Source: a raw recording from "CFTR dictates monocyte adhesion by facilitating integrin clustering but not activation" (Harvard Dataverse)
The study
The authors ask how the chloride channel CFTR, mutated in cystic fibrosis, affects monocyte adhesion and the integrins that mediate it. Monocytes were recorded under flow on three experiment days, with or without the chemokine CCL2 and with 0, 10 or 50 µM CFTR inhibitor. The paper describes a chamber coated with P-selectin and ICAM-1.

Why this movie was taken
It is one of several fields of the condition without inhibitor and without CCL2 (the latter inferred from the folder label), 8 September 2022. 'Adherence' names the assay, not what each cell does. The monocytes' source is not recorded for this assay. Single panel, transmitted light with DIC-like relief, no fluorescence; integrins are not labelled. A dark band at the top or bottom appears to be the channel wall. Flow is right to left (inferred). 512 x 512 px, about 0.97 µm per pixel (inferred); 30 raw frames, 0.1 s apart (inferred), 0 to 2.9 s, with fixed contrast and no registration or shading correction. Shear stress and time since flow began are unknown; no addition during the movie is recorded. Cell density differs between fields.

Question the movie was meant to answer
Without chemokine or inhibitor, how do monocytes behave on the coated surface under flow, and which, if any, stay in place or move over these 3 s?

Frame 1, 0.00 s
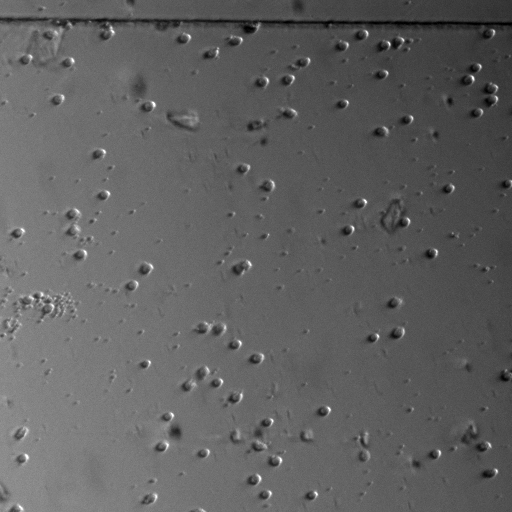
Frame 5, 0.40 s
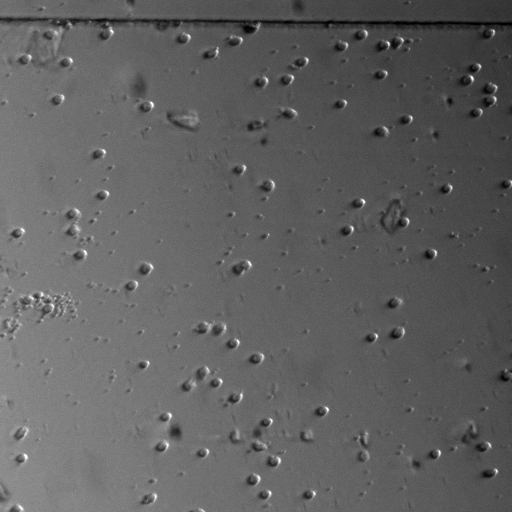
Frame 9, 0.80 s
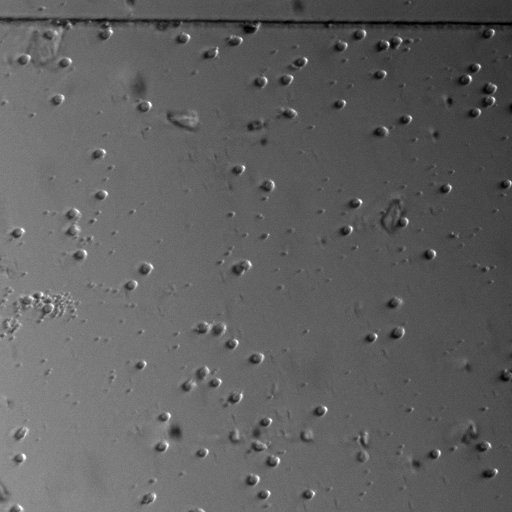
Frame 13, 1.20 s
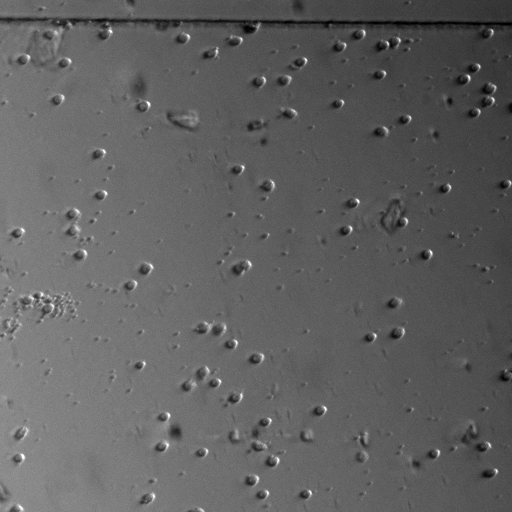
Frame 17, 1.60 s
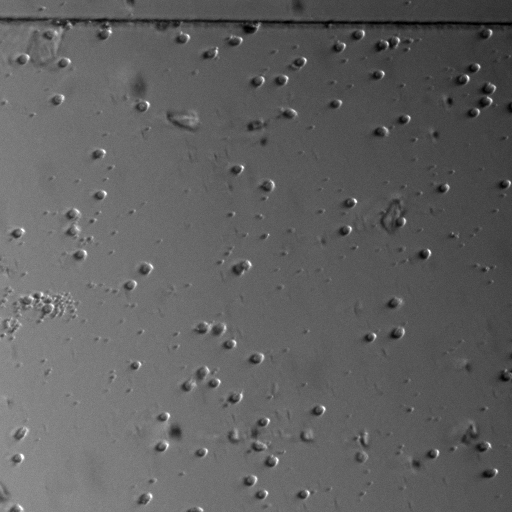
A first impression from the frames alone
Net displacement splits into two groups with an empty gap. The tracking in the notes gives about 25 cells under 0.4 µm, most under 0.1 µm, and about 40 cells at 2-17 µm, with none between. A single population with graded bond number would be expected to leave some intermediate cells. The gap suggests a switch-like difference, such as integrin engagement, nonviable stuck cells, or two subsets. Two near-still cells that later rolled show that the classes can exchange.

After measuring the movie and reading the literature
Monocytes under flow either hold or roll
Over three seconds all 73 tracked objects in this movie either stayed put to within about 0.2 micrometres (30) or rolled about 1.5 micrometres or more downstream (43), and 12 of 17 held cells that were filmed again were still in place.

What holds the still cells cannot be tested here: no integrin block, viability dye or subset marker was recorded. What can be seen is how they move. Without chemokine, 30 of 73 tracked objects, about 25 of them cells, moved no more than 0.21 µm in 2.7 s; 43 moved at least 1.49 µm; none lay between. Restricting to isolated, cell-like objects gives 17 held, 26 rolling and none between. Drift was below 0.04 px. The observation stands.

The inference from the gap is weaker. Rollers averaged about 2 µm/s, and a gamma fit to them alone predicts fewer than two cells at 0.4-2 µm. Averaging matters: the gap vanishes in 0.1-0.3 s windows. In the other five movies 3 of 164 isolated objects fall at 0.3-1.5 µm. A near-zero group plus ordinary rollers suffices; the gap does not itself reveal a molecular switch. The claim that near-still cells later rolled fails in this movie: 0 of 43 rollers paused below 0.2 µm/s in any half second.

A stronger test came from sampling. Field 6 re-films the same patch, shifted 127 px. There, 0 of 35 rollers but 12 of 17 held cells were within 3 px of their place; four were gone and one doublet had changed. Field 6 is probably later, by an uncertain 20-40 s. So arrest outlasts the movie and is sometimes lost.

The four lost cells were the four creeping downstream fastest, at 0.02-0.08 µm/s (p = 0.0005). The first half of the movie gives the same four; the second half keeps three of them on top (p = 0.01). Against this, ranking by total speed mixes in one persisting cell, two lost cells also moved sideways, and one static object gave false creep of either sign. It was found after the fact in one pair of fields. It is a lead for the 60 s recordings.

Integrin arrest is plausible but inferred: the one CCL2 field, which also had inhibitor, was 92% held, against 32-49% in four chemokine-free fields without inhibitor. Stuck or dead cells, or a second subset, remain possible; a small appearance difference does not decide.

The source paper could not be read; its record presupposes rolling and adherent cells. Nearest opened is PMC2824748, where rolling, arrest and transient arrest are established for neutrophils; monocytes adhering without chemokine are noted in PMC1839892. The two groups are a new case of a known kind. Only the creep was not found in print, and it is unproven.

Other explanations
1. Nonviable or nonspecifically stuck cells form much of the held class. For: 12 of 17 persist; no held cell in the overlap was clearly a new arrest. Against: 4 of 17 left, 2 shifted, and the held share is high with CCL2. About 30%; needs a viability dye, not run.
2. Two cell types or subsets. For: slight appearance difference. Against: small, and area (p = 0.07) does not separate them. About 15%; needs markers, not run.
3. One rolling continuum with an accidental gap. For: 3 of 164 isolated intermediates elsewhere; creep. Against: two components beat one in 6 of 6 movies; 12 of 17 held but 0 of 35 rollers keep their place. About 5%.
4. Tracking, drift or projection artefact. Against: drift below 0.04 px, two agreeing methods, planar substrate seen face-on. Below 2%.
5. The emptiness is the thin lower tail of rollers plus 2.7 s averaging, beside a separate near-zero group. For: gamma prediction and window test. Compatible with the main explanation; about 85% as the reason the gap is empty.

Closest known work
Nearest: PMC2824748 (opened in passages), neutrophils on P-selectin/ICAM-1/CXCL1 and a simulation of them. Same: rolling, arrest (at least 30 s) and transient arrest followed by renewed rolling. Differs: neutrophils, chemokine present, no displacement gap or creep in the passages read. It cites the Chang, Tees and Hammer 2000 state diagram (not opened).
PMC1839892 (opened in passages): cites human monocytes on P-selectin/VCAM-1, a small fraction adhering without chemokine, attributed to pre-activation. Differs: VCAM-1, no gap.
PMC5291781 (opened in passages) and PMC9692129 (opened in passages): neutrophils firmly adhered on P-selectin without chemokine. Differ: calcium or integrin readouts, no motion distribution in the passages read.
PMC5663538 (opened in passages): bimodal velocities, but rolling versus free flow.
Left as possibly new: only creep before loss of a held cell, untested beyond four lost cells.

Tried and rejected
Rejected as cause of the gap: drift, repeated frames, tracking error. Rejected in the main movie: exchange between classes within 3 s. Excerpting: each file is 3 s, so slow exchange is invisible within it; field 6 partly repairs this. Not distinguishing: neighbour distance (p = 0.48), area (p = 0.07); position does not explain which held cells were lost (x p = 0.52, y p = 0.90). Overlap was sought among all pairs of movies; only fields 2 and 6 matched convincingly. Debris marks alone are too noisy for creep (±0.05 µm/s). The earlier 31 v 5 creep count included debris and crowded objects and is replaced by 20 v 1 for isolated objects. The held fraction against CCL2 gave p = 1e-19, but the unit is one field, so it is not used. A final search on creep before detachment was refused; a check was the only one on that point.

